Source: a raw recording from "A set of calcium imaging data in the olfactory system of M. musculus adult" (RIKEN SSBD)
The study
In vivo two-photon GCaMP imaging of sensory neuron cell bodies in the olfactory epithelium, their axon terminals in the olfactory bulb, and mitral/tufted cells. The collection compares activity during nasal airflow (natural breathing, artificial sniffing or continuous flow) and during odors.

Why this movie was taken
It is one trial of many in a series on mechanosensory (airflow) responses, not chosen for what it shows. It films olfactory sensory neuron cell bodies in a living mouse; the site and the unnamed odor are inferred from a folder name. GCaMP (variant not recorded) brightens when calcium rises. Both panels show the same 509 x 24 µm strip, 0.66 µm per pixel. Top: fluorescence in gray. Bottom: dF/F against the mean of 42-47 s; black no change, red, yellow then white increasing rises, blue then cyan decreases. There are 282 frames, 0.106 s apart, each the mean of 3 scans, covering 30.0 to 59.8 s of a 60 s recording. Artificial sniffing is inferred at one cycle per 0.6 s. Stimulus times were not recorded; odor onset near 49 s is only inferred from signal timing in sampled trials of the series. The bottom panel is blurred (3 µm); motion and bleaching are uncorrected, and airflow may move the tissue.

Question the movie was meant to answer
Does fluorescence in these cell bodies change during artificial sniffing or around the presumed odor period, and if so when, where and in which direction?

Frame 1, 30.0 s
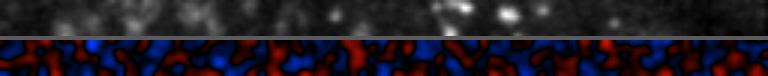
The strip crosses a living sheet of olfactory sensory neurons, whose rounded cell bodies appear as GCaMP-bright spots roughly 5 to 10 µm across. Each neuron normally sends a dendrite to the nasal surface, where its cilia carry odorant receptors, and an axon to the olfactory bulb. From other work, receptor binding raises cAMP through Golf and adenylyl cyclase III. This opens CNG channels, and calcium entry followed by chloride efflux through anoctamin-2 depolarizes the cell. Spikes then open voltage-gated calcium channels, which is probably most of what somatic GCaMP reports. Some of these neurons also respond to airflow pressure, apparently through the same cAMP pathway, so the trial can test whether sniffing alone moves calcium before any odor arrives.

At 30 s the neurons seem to be near baseline. A few somata in one cluster are much brighter than their neighbours, but that may reflect higher GCaMP expression, higher resting calcium or better focus, and does not show a response. Relative to the later 42-47 s reference, small weak rises and falls are interspersed along the whole strip without matching the bright cells, as expected from noise. A single frame cannot reveal sniff-locked activity, which would have to recur about every 0.6 s, or six frames.

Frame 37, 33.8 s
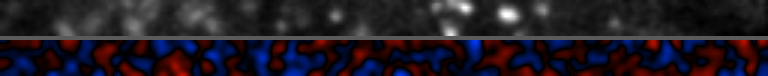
The olfactory sensory neurons stay near rest over these 3.8 s, with no soma showing a calcium rise that builds or persists. The brightest cells keep nearly the same intensity and position. A single burst would normally fade within seconds, so their brightness more likely reflects GCaMP level, steadily high resting calcium or focus, though tonic firing remains possible.

The weak rises and falls reshuffle from moment to moment and are mostly noise, but not entirely. Averaged over its area, the nearly cell-free stretch brightens and dims by 1 to 2% about every 0.6 s, the inferred sniff period. Airflow is therefore probably already acting on the epithelium. Small tissue movement would do this, and so would weak calcium in unresolved dendrites or axons; the bright somata vary too little here to decide.

Quiet somata need not be silent. In other work these neurons fire spontaneously, partly from basal receptor activity, and sparse spikes probably add too little calcium to stand out here. Sniffing, if under way, causes no slow calcium build-up.

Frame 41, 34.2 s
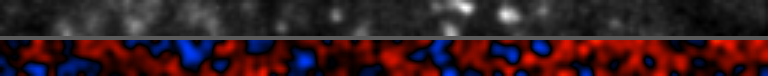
The tissue probably moves briefly here, rather than a set of sensory neurons switching on. Within about one frame, 0.1 s, weak fluorescence rises spread along most of the strip and are most continuous in the stretch with few visible somata. At the same moment the brightest soma loses about 10% and the dimmer one beside it nearly 20%, and the small isolated soma beyond them loses its contrast against the brightened surroundings. Brief depth movement fits this opposite pairing: in-focus somata slip partly out of the plane while out-of-focus light fills the darker gaps. The bright somata shift sideways by only about 0.2 µm, so a slide within the plane would not explain it. Airflow pressure, breathing or heartbeat could each push the epithelium this way.

A true calcium rise in unresolved dendrites, axons or out-of-focus neurons could add to the diffuse signal, since GCaMP can brighten this quickly, but would not explain the dimming somata. The excursion is several times larger than the faint 0.6 s rhythm before it. It could be one unusually strong sniff displacement, or a second movement added to it.

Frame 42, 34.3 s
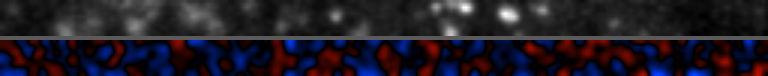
The tissue appears to settle back toward its earlier plane, with no sign that sensory neurons are recovering from a shared calcium rise. Within a single frame, about 0.1 s, the nearly continuous weak fluorescence increase breaks up into the mixed rises and falls seen at rest, including in the stretch with few visible somata. The brightest soma and its dimmer neighbor brighten again as the diffuse signal drops.

This speed strengthens the movement explanation. Somatic GCaMP signals usually take a few hundred milliseconds or more to decay, because calcium must be pumped out or buffered and must also leave the indicator. A change in laser power or detection should have shifted somata and gaps in the same direction. A small calcium signal hidden beneath the movement cannot be excluded, but no soma is left with a lasting rise. One brief excursion still cannot be assigned to sniffing, breathing or heartbeat.

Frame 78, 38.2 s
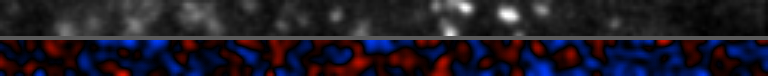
The olfactory sensory neurons remain near rest for another 3.9 s, and no soma shows a calcium rise that builds or lasts. The brightest cluster keeps its average intensity and position.

A small movement does accompany the sniff rhythm. Every 0.6 s or so the cell-poor stretch brightens by about 2% while the brightest soma and its dimmer neighbor dim by about 2%, then the signs reverse. Somata and gaps change in exact opposition with no lag, as they would if the airflow pushed the sheet slightly through the focal plane; a GCaMP signal would be expected to trail and to brighten cells. Sniff-locked calcium smaller than this could still lie beneath it.

A few small rises coincide with dimmer somata: the isolated soma near 36.8 s, and another cell at the far end of the strip from the cell-poor stretch near 37.5 s. The second fills a single frame. A few spontaneous spikes could cause such blips, but noise or slight movement fits equally well.

The large excursion of 34.2 s does not recur in this interval, so it is something more than the ordinary sniff displacement.

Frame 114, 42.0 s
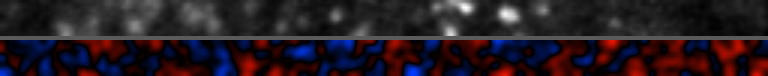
The tissue makes a second strong movement at 38.4 s, while the olfactory sensory neurons show no lasting calcium rise from 38.2 to 42.0 s. At 38.4 s, weak increases fill the cell-poor stretch and much of the strip within one frame, and the brightest soma and its dimmer neighbor lose roughly 15% of their signal. The somata recover within a frame or two and the gaps follow. This repeats the 34.2 s excursion almost exactly, so the same neurons are again probably slipping out of focus, not switching on together.

Between these large events the small displacement continues: the cell-poor stretch still rises and falls by about 2% every 0.6 s, out of step with the somata. A moderate rise at 40.8 to 41.0 s and another beginning at 42.0 s look like larger cycles of this rhythm, although at 42.0 s the dimming of the somata is barely above noise.

Airflow from the inferred sniff probably drives the regular part. Why occasional cycles become several times larger is unclear; breathing or heartbeat adding to the sniff displacement is possible. Calcium in unresolved processes could contribute, but mechanosensory calcium is still undemonstrated.

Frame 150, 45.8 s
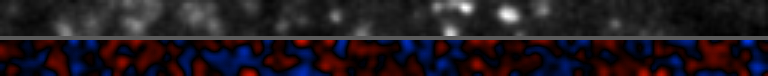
The olfactory sensory neurons still show no calcium rise that builds or lasts, but the tissue probably makes another brief movement near 45.2 s. After modest, widespread decreases around 43.6 to 44.0 s, weak increases fill most of the cell-poor stretch at 45.2 s. The brightest soma's dimmer neighbor loses about 20%, and the isolated soma beyond it also fades. By 45.8 s the gaps are back near baseline and both somata have largely recovered.

This repeats the pairing seen at 34.2 and 38.4 s, so the same neurons are probably slipping slightly out of focus each time. The moments about 0.6 s before and after lack a movement this large, yet a smaller one of the same sign, about 2% in the gaps and 3% in the dimmer neighbor, recurs throughout at the sniff period. Airflow therefore seems to move the sheet in every cycle, with an occasional cycle enlarged by something else, perhaps breathing.

These moments lie inside the 42-47 s reference, so small sustained activity would be partly absorbed into the baseline. They provide the quiet comparison before the presumed odor.

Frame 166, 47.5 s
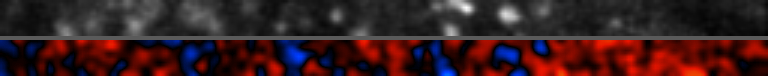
The tissue probably shifts briefly twice more, at 46.3 s and more strongly at 47.5 s, while the sensory neurons themselves show no lasting calcium rise. Both times, weak increases spread through the cell-poor stretch as the brightest soma and its dimmer neighbor lose signal, the neighbor by about 20%. Between them, at 46.6 to 47.2 s, those somata recover. At 47.5 s the increase also reaches other parts of the strip, but decreases at several somata still favor depth movement over shared activation.

With the 45.2 s event, the spacing is now about 1.1 to 1.2 s, close to two inferred sniff cycles. The small displacement at every 0.6 s continues beneath these, so a second, slower rhythm such as breathing could be adding to it and enlarging some cycles. Alternate sniffs pushing harder would look similar. Calcium in unresolved processes could still add to the stronger excursion. It precedes the presumed odor onset, so whether it persists beyond a frame or two will be informative.

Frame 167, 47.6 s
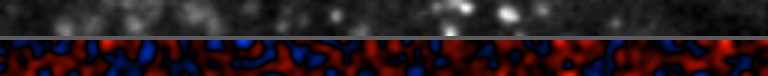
The tissue appears to settle back toward its resting plane, so the stronger excursion at 47.5 s was probably movement and not the start of a sensory response. Within one frame, about 0.1 s, the broad fluorescence increase in the cell-poor stretch breaks into patchy, weak rises and falls. At the same time, the marked decreases around the brightest soma and its dimmer neighbor disappear, and both look brighter again.

As at 34.3 s, the fall is faster than somatic GCaMP usually allows, and the opposite recovery of cells and gaps fits refocusing. Some weak increases remain in the cell-poor stretch, so the return may be incomplete, or they may be noise. A small calcium change in unresolved processes is still possible, but no soma is left with a clear rise. The neurons therefore still look near rest shortly before the presumed odor onset, and this single return does not show whether sniffing or breathing moved the tissue.

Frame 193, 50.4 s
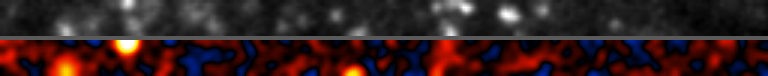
A few olfactory sensory neurons now switch on, the first calcium rises in this trial that build and last. Three somata begin almost together, between about 48.5 and 48.8 s. The first, barely visible at rest, climbs fastest and is at the top of the dF/F scale by 50.4 s. The second, about 45 µm away, starts with it and climbs more slowly but steadily. The third, farther along, is already clear by 49.5 s and reaches its strongest level so far at 50.4 s. A smaller rise, about 10%, appears beside the bright cluster.

Movement fits poorly: the rises outlast the earlier excursions, the responding cells lie at opposite edges of the strip, and the brightest soma stays steady.

The timing matches the presumed odor onset, and the same somata rise within a few tenths of a second of this time in three other trials of the series, as a scheduled stimulus would make them. Each mature neuron typically expresses one receptor type, so sparse activation is expected, with cAMP signaling driving repeated spikes and calcium entry. Receptor affinity could set the different slopes. Airflow alone is less likely, since inferred sniffing produced nothing similar earlier, but an unrecorded airflow change remains possible.

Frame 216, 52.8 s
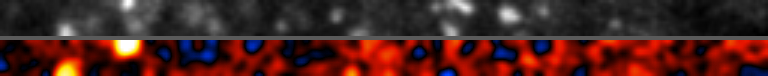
All three activated sensory neurons stay calcium-loaded through these 2.4 s, but they reach their peaks at different times. The first sits at the top of the dF/F scale, although its fluorescence keeps rising until about 52 s. The second, about 45 µm away, climbs without a break to a peak near 51.6 s and then eases slightly. The third peaks earliest, around 50.4 to 51 s, and has lost roughly a fifth of its rise by 52.8 s while remaining clearly raised.

Sustained somatic calcium suggests continued spiking, probably with odor still present, though slow calcium clearance could prolong the signal. The third cell may have a weaker receptor match or stronger adaptation; in other work, calcium-calmodulin desensitizes CNG channels. Because it lies at the strip's edge, slight drift could also contribute.

The small rise beside the bright cluster averages about 10% through this interval, so a weak response there is likely.

At 52.8 s, a diffuse increase fills the cell-poor stretch and the middle of the strip as the brightest soma and its dimmer neighbor fade. This again favors tissue movement over wider recruitment. The strong responses persist through it.

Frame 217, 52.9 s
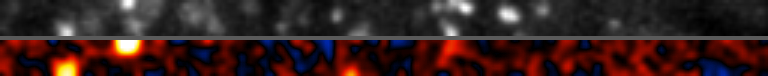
The tissue appears to settle back toward its usual plane, and the activated sensory neurons keep their high calcium through the return. Within one frame, about 0.1 s, the diffuse increase across the cell-poor stretch and middle of the strip breaks into weak, mixed changes, while the brightest soma and its dimmer neighbor regain signal. As at 34.3 and 47.6 s, this is faster than somatic GCaMP normally decays, which supports refocusing over a brief recruitment of many neurons.

The contrast helps separate the two processes: movement reverses within a frame, whereas the responses have lasted about 4 s, probably through continued spiking. The third neuron still shows a clear, if weaker, rise at the strip's edge. The small rise beside the bright cluster is present too; it swings with the tissue movement but has stayed positive on average since the responses began, so weak calcium there is more likely than refocusing alone.

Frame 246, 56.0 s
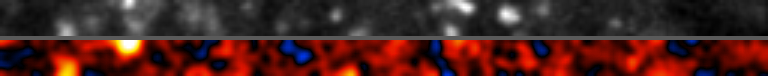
The activated sensory neurons stay calcium-loaded for another 3 s, but all now decline slowly from their peaks. The first still fills the top of the dF/F scale, which hides its loss, yet its fluorescence falls by about a fifth of its rise. The second loses a similar fraction, and the third continues to fade while remaining raised. Cells near them do not dim, so bleaching is an unlikely cause. Slower spiking through adaptation, falling odor concentration, or gradual calcium clearance after the odor ended could each explain it; odor offset is unknown.

The small rise beside the bright cluster swings up and down with the sniff-period movement, so it seems to vanish and return, but its average stays above baseline. A weak response there remains likely. The brightest soma has crept up by 5 to 10%, which slow drift in focus could explain.

The tissue probably shifts at 54.8 s and again at 56.0 s. Both times weak increases spread through much of the strip while the brightest soma's dimmer neighbor loses about 15%. This again suggests brief movement, with no clear recruitment of further neurons.

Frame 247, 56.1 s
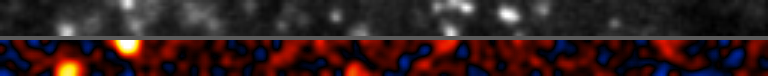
The tissue appears to settle back toward its usual plane, while the activated sensory neurons keep their calcium raised. Within one frame, about 0.1 s, the weak increase across much of the strip, including the cell-poor stretch, breaks into mixed small rises and falls, and the brightest soma and its dimmer neighbor regain signal. As after the earlier excursions, this is faster than somatic GCaMP usually decays, so refocusing explains it better than brief recruitment of many neurons.

The first responder stays near the top of the dF/F scale. The second looks somewhat stronger than at 56.0 s, so its apparent weakening at that one moment was probably movement or noise. That does not undo its slower decline, which has been gradual over several seconds and is shared by the other responders. The third keeps a small rise at the strip's edge. The two strong responses still fit continued, perhaps slowing, spiking, but one frame cannot show whether they are ending.

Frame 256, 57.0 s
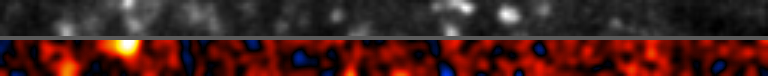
The tissue probably shifts again at 57.0 s, and the two strongly activated sensory neurons keep raised calcium up to that moment. Weak changes persist from 56.1 to 56.9 s, with decreases across part of the cell-poor stretch near 56.7 to 56.8 s. Within about 0.2 s, increases then fill that stretch and much of the strip, while the brightest soma and its dimmer neighbor fade. This opposite pairing again favors depth movement over wider odor recruitment.

The excursion follows the one at 56.0 s by about 1 s, and a rise about half as large falls between them near 56.5 s. That fits a displacement at every inferred sniff whose size varies, perhaps because breathing or another slower rhythm adds to it.

The first responder remains near the top of the dF/F scale, consistent with continued spiking. The second holds well until about 56.7 s, then weakens sharply at 57.0 s. Because that drop coincides with the shift and the cell lies at the strip's edge, it should not be read as a sudden fall in calcium, in contrast to its slow decline over the previous seconds. The third keeps a modest, fluctuating rise.

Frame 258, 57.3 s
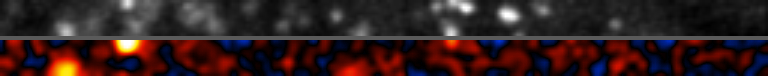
The tissue appears to settle back toward its usual plane, and the second responding neuron regains the signal it lost at 57.0 s. It recovers within about 0.1 s and holds at 57.3 s, so that sudden drop was probably mostly movement. The slower fall is a separate matter: even after the recovery it sits well below its peak near 51.6 s, so adaptation, falling odor or calcium clearance remains likely. The first responder stays near the top of the dF/F scale, where its own partial decline is hidden, and its raised area becomes more compact, as refocusing would produce. Both still fit continued spiking, nearly 9 s after the rises began.

The broad increase thins by 57.1 s and gives way to mixed rises and falls by 57.3 s, including in the cell-poor stretch, while the brightest soma and its dimmer neighbor brighten again. This return takes perhaps two frames, so a small calcium contribution is harder to exclude by speed alone, but the opposite pairing still favors movement.

The third neuron keeps a modest rise. The small rise beside the bright cluster is present again, still close to the size of the movement signal there.

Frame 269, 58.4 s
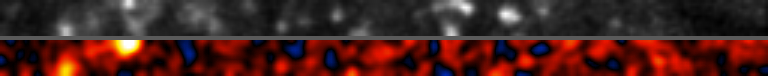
The tissue probably shifts once more at 58.4 s, while the activated sensory neurons keep their raised calcium. From 57.5 to 58.2 s weak changes stay mixed. By 58.4 s increases fill the cell-poor stretch and much of the strip as the brightest soma and its dimmer neighbor fade, again favoring depth movement over wider odor recruitment. The gap since the 57.0 s excursion is about 1.3 to 1.4 s, against about 1 s before it. The large shifts are thus irregular, while smaller ones keep recurring at the sniff period; a slower movement such as breathing adding to the sniff displacement would give this mixture.

The first responder remains near the top of the dF/F scale, about 10 s after its rise began, so continued spiking is likely. The second holds roughly level through 58.2 s, well below its peak, and dips with the shift, as it did at 57.0 s. The third still fluctuates weakly, most clearly raised at 58.0 s. The rise beside the bright cluster has become small and hard to separate from the movement there.

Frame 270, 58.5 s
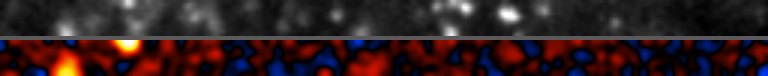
The tissue appears to settle back toward its usual plane, and the second responding neuron regains calcium signal within about 0.1 s. Its dip at 58.4 s was therefore probably mostly movement, as at 57.0 s, and not a sudden fall in calcium. The first responder stays near the top of the dF/F scale, with a more compact raised area. Both still fit continued spiking about 10 s after their rises began; they have declined slowly from their peaks but have not ended.

Over the same frame, the increase across the cell-poor stretch breaks into weak rises and falls, while the brightest soma, its dimmer neighbor and the isolated soma brighten or sharpen. The speed and opposite pairing again favor refocusing over a brief recruitment of many neurons. The brightest soma sits slightly above its reference, as it has between shifts for several seconds, which slow drift in focus could explain without new activity. The third neuron keeps a modest rise at the strip's edge, weak in this one frame.

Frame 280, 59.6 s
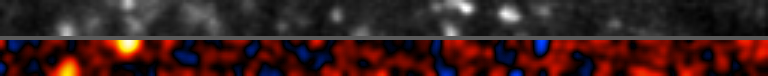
The two strongly activated sensory neurons stay calcium-loaded almost to the end of the recording, though both are now well below their peaks, and the tissue probably shifts once more. The first remains high on the dF/F scale. The second fluctuates on top of its slow decline, and its raised area shrinks at 59.4 to 59.6 s as the shift develops. Responses lasting about 11 s fit continued spiking at a falling rate, or slow calcium clearance if the odor has already gone; their end is not captured. The third keeps a small rise, close to noise in single frames.

After mixed changes with some decreases at 59.3 s, weak increases build through the cell-poor stretch by 59.6 s as the brightest soma and its dimmer neighbor fade, the neighbor by nearly 20%. This again favors depth movement, about 1.2 s after the last excursion, which fits two sniff cycles or a slower breathing rhythm.

Overall, a few somata show lasting increases around the presumed odor period. Sniffing moves the tissue slightly throughout, but sniff-driven calcium remains undemonstrated.

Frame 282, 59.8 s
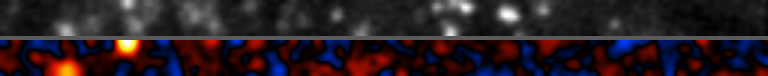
The tissue appears to settle back toward its usual plane as the recording ends, with both strongly activated sensory neurons still calcium-loaded. Over two frames, about 0.2 s, the increase in the cell-poor stretch breaks up and gives way to mixed changes with many weak decreases, while the brightest soma and its dimmer neighbor brighten again. That opposite pairing favors refocusing, and any slight undershoot could be the other side of the movement, or noise.

The first responder has begun to drop below the top of the dF/F scale. The second regains its wider raised area, so its brief shrinkage was probably mostly movement. Over the last second both average about two thirds of their peak rise, and the third only about a third of its own, near the noise in a single frame. Calcium has therefore been falling slowly in all three.

Two neurons remain active for about 11 s after the rises began, probably through continued but slowing spiking, although slow clearance after odor offset would also fit. Neither the end of the response nor any sniff-locked calcium is shown.

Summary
Olfactory sensory neurons convert receptor binding into cAMP, open CNG channels and fire; in other work, spike-driven calcium entry probably supplies most somatic GCaMP signal. From 30.0 to about 48.4 s these neurons stayed near rest, with no soma showing a lasting rise. Throughout, a small movement recurred every 0.6 s: cell-poor tissue brightened by about 2% as bright somata dimmed, in exact opposition. Some events were several times larger (34.2, 38.4, 45.2, 46.3 and 47.5 s) and reversed within a few frames. This favors airflow or breathing pushing the epithelium through focus, not shared activation.

Three somata then brightened almost together, from 48.5 to 48.8 s. The two strongest, about 45 µm apart, peaked near 52.6 and 51.6 s and still held about two thirds of their peak rise at 59.8 s. The third peaked near 50.7 s and ended at about a third. A rise of about 10% beside the bright cluster was probably a weak response. Large excursions continued at 52.8, 54.8, 56.0, 57.0, 58.4 and 59.6 s without lasting recruitment. The sparseness fits each mature neuron typically expressing one receptor type.

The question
Around the presumed odor period, yes: fluorescence rises in three somata at the strip's edges, starting at 48.5 to 48.8 s, and then declines slowly without reaching baseline in the two strongest. No soma shows a convincing sustained decrease. The same three somata rise at 48.3 to 48.8 s in three other trials, which supports a scheduled stimulus, although odor itself was not recorded.

During artificial sniffing, fluorescence also changes, by about 2% at the 0.6 s period from the start to the end of the movie: up in cell-poor tissue, down in the brightest soma and its neighbor. The opposite signs and absence of lag make this mostly tissue movement. No slow calcium build-up appears before 48.4 s, and the three later responders show no detectable sniff-locked signal. Calcium changes of a few percent could still be hidden.

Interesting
1. The responders start together but differ in slope, peak time and persistence, in the same order in three other trials. Receptor affinity, adaptation or local odor delivery could explain this; the common slow fall could be adaptation, odor removal or calcium clearance. I am confident of the differences, not of the cause. Recorded odor timing and a concentration series would test it.

2. Resting brightness does not predict responsiveness. The brightest somata never clearly respond, while the first responder was barely visible. They may lack a matching receptor, express more GCaMP, or have high resting calcium. The observation is fairly secure, the cause unknown. An odor panel and a final depolarization would help.

3. Sniff-period movement forms the same spatial map in all four trials, so it could easily be mistaken for mechanosensory calcium. Larger excursions tend to fall on its gap-bright phase, and a weaker rhythm near 1.1 to 1.2 s may enlarge them. Breathing is plausible but unproven, and at about nine frames per second a faster heartbeat could appear slow. Logging respiration and airflow, with a calcium-insensitive fluorophore, would separate movement from calcium; blocking cAMP signaling would test any remaining airflow response.

